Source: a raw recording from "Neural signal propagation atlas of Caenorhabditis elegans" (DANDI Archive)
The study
The authors activate single head neurons of C. elegans one at a time with light while imaging calcium across the head, to map how activity passes between neurons and compare this with the anatomical wiring.

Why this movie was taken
It is a 59 s excerpt of one recording of many (113 wild-type-background animals, up to 40 min each), collected to build the atlas; it was not chosen for what it shows. The worm (L4, strain AML462, worm 72) is immobilized but awake. Neurons express nuclear GCaMP6s (brighter = more calcium) and the light-activated actuator GUR-3/PRDX-2. Small spots are neuronal nuclei; much larger blobs are probably not neurons. Left: fluorescence. Right: change from the first 7 s, orange up, blue down, saturating at ±68%, each frame averaged with the one before. Paired orange and blue edges mean movement. A ring marks the laser's aim from 3 s before a pulse and is red during it. Two-photon pulses: CEPDR, 7.7–8.2 s; RIMR, 38.5–39.0 s. A flash only during a pulse can be artefact. Each frame is a maximum projection of about 25 planes, 2 per second, so depth is lost; motion and bleaching are uncorrected. Scale not recorded; the view may be rotated or mirrored.

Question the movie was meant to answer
Does calcium change in the targeted neuron or in other neurons around each pulse, and if so where, when and in which direction?

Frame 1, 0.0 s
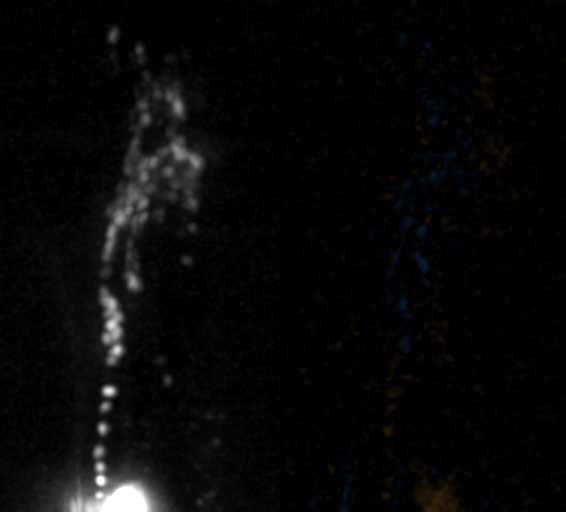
This is the awake nervous system of an immobilized L4 worm. The head neurons' nuclei crowd into ganglia around the pharynx and nerve ring, where their processes synapse. The crowded region tapers into a compact cluster, probably the retrovesicular ganglion, and then a single file of nuclei that fits ventral-cord motor neurons. The very bright body beside the cord is too large for a neuronal nucleus and is probably a non-neuronal cell.

Many C. elegans neurons signal with graded voltage changes. Depolarization opens calcium channels, and nuclear GCaMP6s reports the resulting rise with some delay. Light acting through GUR-3/PRDX-2 should depolarize one chosen cell: first CEPDR, a dopaminergic mechanosensory neuron, then RIMR, a tyramine-releasing neuron linked to reversals. The test is whether synapses, gap junctions or extrasynaptic transmitters carry either signal onward.

For now the network is unstimulated, with no laser target marked. Many ganglion nuclei sit slightly below their own average for the first 7 s, while some cord nuclei sit slightly above it. These weak differences may be spontaneous activity or slight movement; uniform bleaching would make early nuclei brighter, so it does not explain the dimmer ones. Steady brightness differences between cells also reflect reporter expression, so only changes over time can reveal activity.

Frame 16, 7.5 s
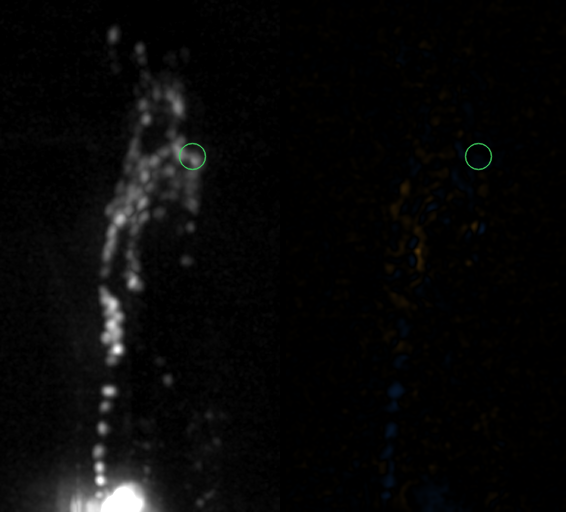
The network stays at rest, and CEPDR, now marked but not yet illuminated, shows no calcium rise; its nucleus drifts down by roughly a fifth between 1 and 7.5 s. The marked spot lies at the margin of the head ganglia, on the side away from the ventral cord's line, which fits a dorsal CEP neuron. With no light yet opening its GUR-3/PRDX-2 pathway, this gentle decline, from falling calcium, bleaching or slight displacement, is the baseline any response must reverse.

Elsewhere, groups of ganglion nuclei brighten slightly around 5 s and partly reverse a second later. Nuclear GCaMP6s usually decays over seconds, so such shared reversals probably reflect small movements more than calcium; this weakens my earlier suggestion of spontaneous activity. By 7.5 s, paired brighter and dimmer edges among the ganglion nuclei show that the tissue has shifted slightly, perhaps through residual muscle or pharyngeal activity. Ventral-cord nuclei are faintly dimmer together, which movement or bleaching could explain. Because these changes precede the pulse, none is a response to CEPDR.

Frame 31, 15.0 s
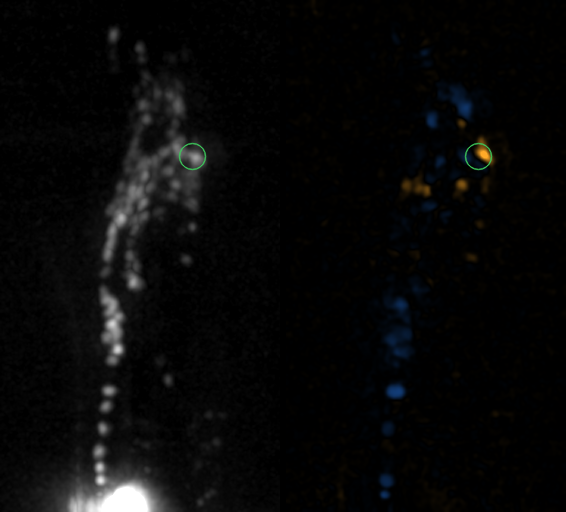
CEPDR probably responds to its light, but slowly: after a continuing slight decline its nucleus turns upward at about 12 s, roughly four seconds after the pulse, and by 15 s is some 45-50% brighter than just before the rise. That lag excludes a laser flash. In other recordings of this dataset, AVG, AFDL and two unidentified targets in three other worms also began to rise about three to five seconds after their pulses, so slow GUR-3/PRDX-2 signaling, calcium entry and nuclear GCaMP6s kinetics explain the delay well. A faint dim inner edge shows the nucleus shifting slightly outward, but the signal summed over the whole target area rises too, so displacement alone does not account for it.

During the pulse itself, at 8 s, a brief haze appears beside the target and isolated nuclei behind it jerk forward for about a second, a short tissue twitch. Other neurons then change. A nearby ganglion nucleus rises by about 60% by 13 s and a small ventral-side group gains calcium, while anterior nuclei, the retrovesicular cluster and the first cord nucleus dim. Several of these begin by 11 s, before CEPDR's visible rise, so simple downstream transmission is not established; a spontaneous shift in network state could explain them. Cord dimming had faded around 10-11 s before returning unevenly, so bleaching is an unlikely cause and reduced motor-neuron activity is plausible.

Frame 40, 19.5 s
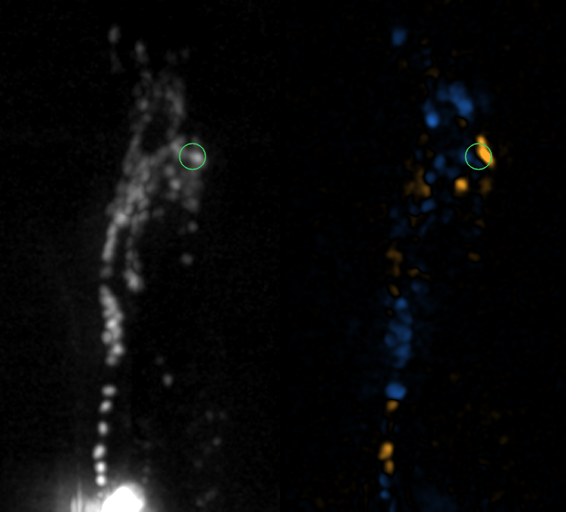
The motor circuit now splits into opposing activity. From about 16 s, two neighbouring ventral-cord neurons gain calcium, most clearly by 19.5 s, and the second neuron along the cord rises with them, while the retrovesicular cluster stays low and the first cord nucleus falls to about half its starting brightness. A nucleus at the ventral rear of the head ganglia also begins a slow gain, about 20% by now. Nuclei side by side change in opposite directions with little displacement, so calcium is likelier than movement. In other work, immobilized worms still cycle through forward and reversal motor commands (PMC6624016); a similar switch is possible here, but these cells are unidentified and CEPDR need not have caused it.

CEPDR reaches its plateau, holding roughly 45-50% above its level before the rise from 15 to 19.5 s. The bright outer edge beside a dim inner one arises because the nucleus has also drifted outward and forward by a fraction of its width, which exaggerates the response but does not create it; a neighbouring nucleus cannot be excluded. The nearby ganglion nucleus keeps strengthening in place, to almost double its baseline, whereas the ventral-side group weakens somewhat. Anterior nuclei dim further, and the one nearest the nose joins them.

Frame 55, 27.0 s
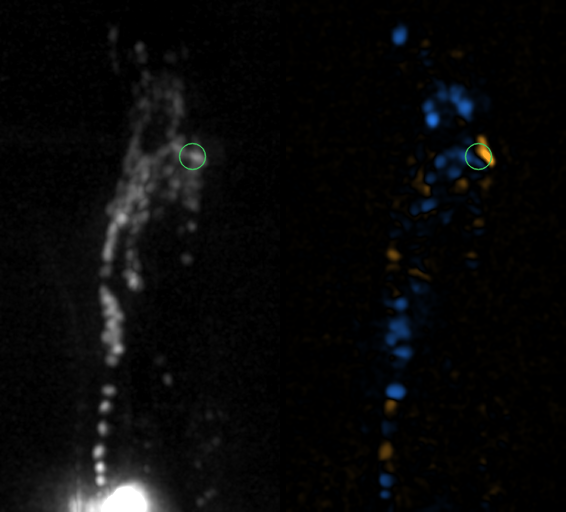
CEPDR's calcium now declines while the wider network keeps the pattern it entered after about 11 s. From its plateau at 15-19.5 s the target nucleus loses brightness steadily, and by 27 s most of its gain is gone, as expected when calcium is cleared and GCaMP6s unbinds it. A delayed rise, plateau and slow decay support a driven response more than movement; the bright outer and dim inner edges that persist record the nucleus's small lasting outward drift.

The nearby ganglion nucleus does not follow this decay. It reaches about double its baseline again near 23 s, dips around 26-27 s and stays elevated, flickering together with isolated nuclei across the head, so part of its unevenness is movement in depth. In the ventral cord, the more posterior of the two adjacent active neurons loses its gain soon after 19.5 s, but its neighbour and the second neuron along the cord stay roughly 20-50% up. The nucleus at the ventral rear of the head ganglia holds its slow gain.

Anterior nuclei, the first cord nucleus and the retrovesicular cluster stay low, and the nucleus nearest the nose dims further. With some neurons held high and others low, a lasting shift in network state is a better reading than brief, separate events or bleaching.

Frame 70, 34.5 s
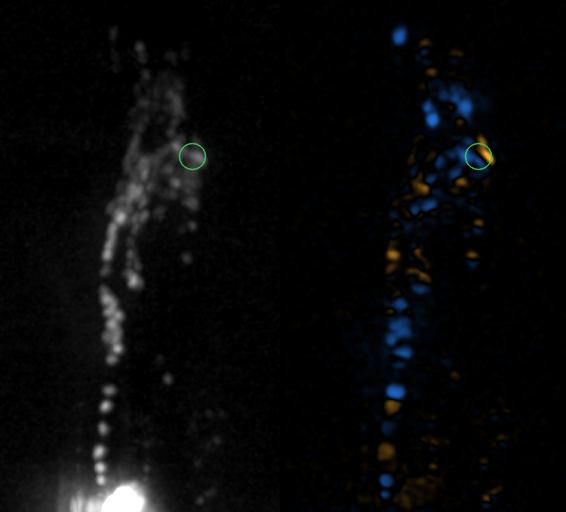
The network holds a divided state, with some neurons persistently active and others quiet, and no new calcium wave spreads through it. No light was delivered in this stretch, which serves as the baseline for RIMR. The retrovesicular cluster, the first cord nucleus behind it, many anterior nuclei and the one nearest the nose stay below their starting level; the first cord nucleus and the strongest anterior dimmers are down by about 60% or more. Because their dimming barely deepens over these seconds, steady bleaching alone explains it poorly; lasting low activity fits better.

On the other side, two non-adjacent cord neurons stay about 20-60% above baseline, the ganglion nucleus near CEPDR recovers to about 60-80% above it, and the nucleus at the ventral rear of the ganglia keeps its slow gain of roughly 30%. The cord pair weaken and recover together around 29-33 s, so slight motion adds to their signal. Around 31 s, two isolated nuclei behind the target, on the side away from the cord, jump forward for about a second and then mostly return. That is a brief forward shift of tissue, perhaps muscular, and not neuronal firing.

CEPDR has returned to about its pre-pulse brightness by 29-31 s, so its response has run its course; the paired edges that remain mark its displaced position.

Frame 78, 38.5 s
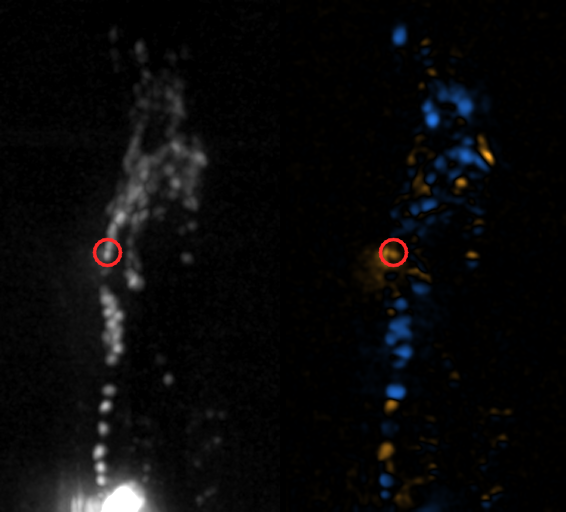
RIMR has just come under the light, but neither it nor its partners show an identifiable calcium response yet. The marked nucleus, toward the ventral rear of the head ganglia, is the one that has climbed slowly since about 16 s and now sits roughly 35% above its starting level. A response must exceed this spontaneous or network-driven ramp. Around 36 s it weakened briefly, together with both active cord neurons and the ganglion nucleus near CEPDR, so that dip was a shared movement or focus change. Depth is lost, so a neighbouring nucleus may contribute.

As the pulse begins, a haze brightens beside the target and extends past the nuclei. Its abrupt onset and spread fit scattered laser light better than neuronal calcium, while the nucleus itself barely changes.

In other work, RIM forms gap junctions with AVA, a reversal command neuron, and releases tyramine and glutamate (PMC8570696), so quick and slow effects are both possible. For now the anterior nuclei, retrovesicular cluster and first cord neuron remain low and the two active cord neurons high, while CEPDR has fallen slightly below its pre-pulse level, giving a fairly stable baseline.

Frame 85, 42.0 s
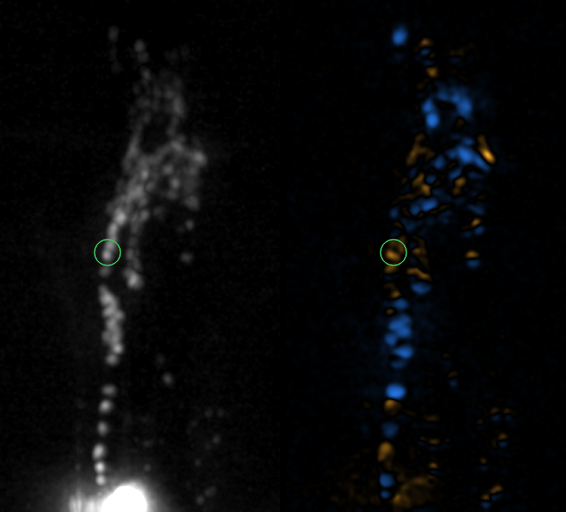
RIMR shows no clear calcium response in the three seconds after its pulse, and no wave of activity spreads from it. The haze is strongest as the pulse begins and the target flashes at 39 s; both are gone from the raw signal by 39.5 s, which supports scattered laser light. The nucleus then returns to its pre-pulse elevation, about 35% above the start, and only flickers. Three seconds may be too soon to decide: CEPDR needed about four seconds to begin its visible rise, so a response through GUR-3/PRDX-2 could still be developing, or this cell may have been driven poorly.

Patches just behind RIMR and farther forward in the ganglia brighten slightly at 40 s, ease, then brighten again by 42 s. The two isolated nuclei across the head still show the bright anterior and dim posterior edges left by a small lasting forward shift, so such weak, edge-like patches are likelier displacement than synaptic recruitment. The retrovesicular cluster, first cord neuron and anterior nuclei stay low, and the two active cord neurons do not gain. No reversal-circuit activation is evident.

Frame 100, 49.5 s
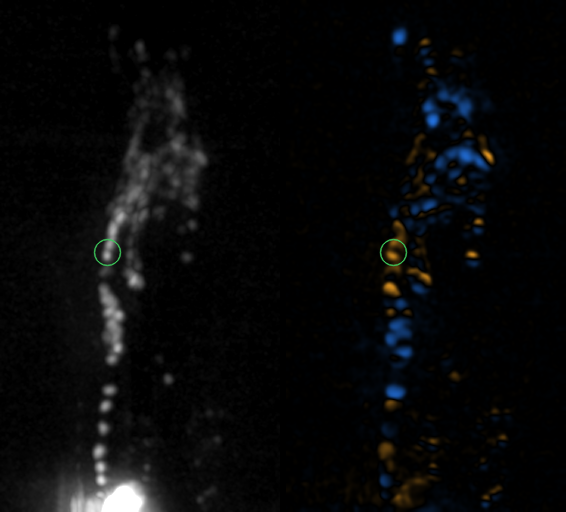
One neuron at the front of the retrovesicular cluster, just behind RIMR, is probably gaining calcium. Its nucleus is only faintly elevated at 42-43 s, then climbs to about 30-40% above baseline by 47-49.5 s, ten seconds after the pulse. No matching dim edge grows beside it, and the isolated nuclei across the head jerk forward only briefly, at 43.5-44 s, so movement does not track the climb. The delay could fit slow RIMR signaling or extrasynaptic transmitter, but also spontaneous activity; one trial cannot decide. Known tyramine receptors include the chloride channel LGC-55 and the inhibitory SER-2 pathway (PMC3614513), so a rise would not be their simplest effect.

RIMR itself stays near 40% above its starting level, barely more than before the light, so the interval in which CEPDR had clearly risen passes without a comparable response here. Signal just anterior to it strengthens from about 45 s, perhaps from a neighbour or slight shift.

The divided network state begins to loosen. From about 46 s the first cord neuron starts a slow recovery, anterior nuclei begin to regain a little signal, and the long-elevated ganglion nucleus near CEPDR weakens by 49 s. The two active cord neurons remain high around 46-47.5 s, then start to ease.

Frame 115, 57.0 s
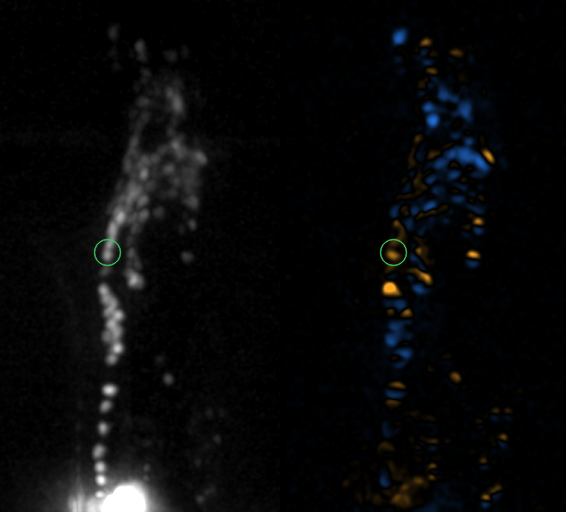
The neuron at the front of the retrovesicular cluster now holds high calcium, which strengthens my earlier reading. It steps up between 51 and 52 s, reaches the display limit by about 53 s and remains high at 57 s, 18 s after the pulse. The isolated nuclei across the head jerk forward at 52 s, but they are back at once whereas this nucleus stays bright, so the twitch does not explain the plateau. Such a plateau suggests sustained depolarization rather than one brief burst, but RIMR shows no climb of its own, so the light cannot be credited as the cause.

The wider network is reversing the state it entered after about 11 s. The first cord neuron, already recovering, rises from about half its starting brightness at 50 s to almost its full starting level at 57 s, with its nucleus displaced too little to account for this. Parts of the cluster and several anterior nuclei also regain signal, while the two active cord neurons lose much of their gain and the ganglion nucleus near CEPDR is back at baseline from about 51 s. Recovery argues against bleaching as the main cause of the earlier dimming. These opposite changes look like a motor-state change, either spontaneous or delayed modulation; one trial cannot separate them.

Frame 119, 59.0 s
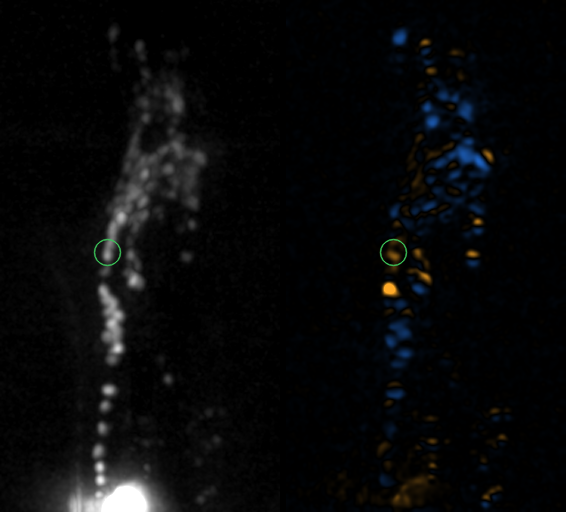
The neuron at the front of the retrovesicular cluster holds its high calcium to the end, 20 s after RIMR's pulse. Its nucleus stays at the display limit while its surroundings barely change, so sustained depolarization remains the best reading, although saturation would hide a slow rise or fall.

The wider motor shift I described at 57 s largely persists. The first cord neuron dims a little from about 58 s but remains at roughly three-quarters or more of its starting brightness, against about a third to two-fifths before it recovered, and the two cord neurons that were active are back near baseline. The cluster and the anterior nuclei keep part of the signal they regained, though the nucleus nearest the nose is still far below its start.

RIMR keeps only its modest elevation, which was in place before its light, so it shows no convincing response. CEPDR is now well below its starting brightness, through bleaching, displacement or falling calcium, but its earlier rise four seconds after the pulse remains a probable response. The late cluster neuron is the clearest activation after RIMR's pulse, but only repeated trials could separate delayed signaling from spontaneous activity.

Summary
The worm's head ganglia and ventral cord form a network in which graded voltage changes open calcium channels, and nuclear GCaMP6s reports the calcium with a delay. Light through GUR-3/PRDX-2 should depolarize one chosen neuron, and its synapses, gap junctions or released transmitters could affect others.

The network was quiet apart from small movements until CEPDR's pulse at 7.7-8.2 s. CEPDR turned upward at about 12 s, held roughly 45-50% above its level before the rise from 15 to 19.5 s, and returned to its pre-pulse level by about 29-31 s. From about 11 s the wider network divided: anterior nuclei, the retrovesicular cluster and the first cord neuron fell, while a ganglion nucleus near CEPDR, other cord neurons and, more slowly, RIMR rose. This state lasted until about 46 s and then largely reversed.

RIMR's pulse at 38.5-39.0 s produced a brief haze, probably scattered light, but no clear rise in RIMR. One neuron at the front of the retrovesicular cluster climbed from about 45 s, stepped up at 51-52 s and stayed high to 59 s.

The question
The movie answers this partly. CEPDR probably responds: its nucleus brightens from about 12 s, peaks at 15-19.5 s and decays. It also drifts outward, which causes the paired edges, but the signal summed over the target rises too, and targets in other worms of this dataset show a similar lag of about three to five seconds. RIMR does not show a convincing response: it had climbed since about 16 s, flashes with the haze, then stays near its earlier level (38.5-49.5 s).

Other neurons do change. After CEPDR's pulse, a nearby ganglion nucleus nearly doubles and stays raised until about 48 s, two non-adjacent cord neurons rise, and the anterior nuclei, cluster and first cord neuron fall (15.0-34.5 s). After RIMR's pulse, the front cluster neuron rises (49.5 and 59.0 s) and the first cord neuron recovers (57.0 s). Some changes after CEPDR's pulse precede CEPDR's visible rise, and there is one pulse per target, so changes in other neurons cannot be attributed to the light.

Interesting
1. CEPDR's rise starts about four seconds after a half-second pulse, then lasts many seconds. Slow GUR-3/PRDX-2 signaling may set this delay. My confidence is moderate, because a shifting neighbour could contribute. Repeated and sham pulses with a calcium-insensitive reference in the same nucleus would test it.

2. Neighbouring cord neurons held opposite activity for about 30 s: the first fell to about two-fifths of its starting brightness while the second and fourth rose, and the pattern largely reversed by 57 s. With RIMR's slow gain and the anterior dimming, this could be a spontaneous change of motor command, as occurs in immobilized worms (PMC6624016). I am fairly confident of the opposing changes but not of their meaning; identifying the cells and imaging them alongside AVA and AVB would test it.

3. The front cluster neuron holds high calcium for about seven seconds to the end. This could be a sustained depolarized state, part of the network's reversal, or a slow transmitter effect. I am fairly confident of the calcium rise but not of its cause. Repeated RIMR pulses, sham pulses and tyramine-deficient *tdc-1* mutants, with the cell identified, would test this.

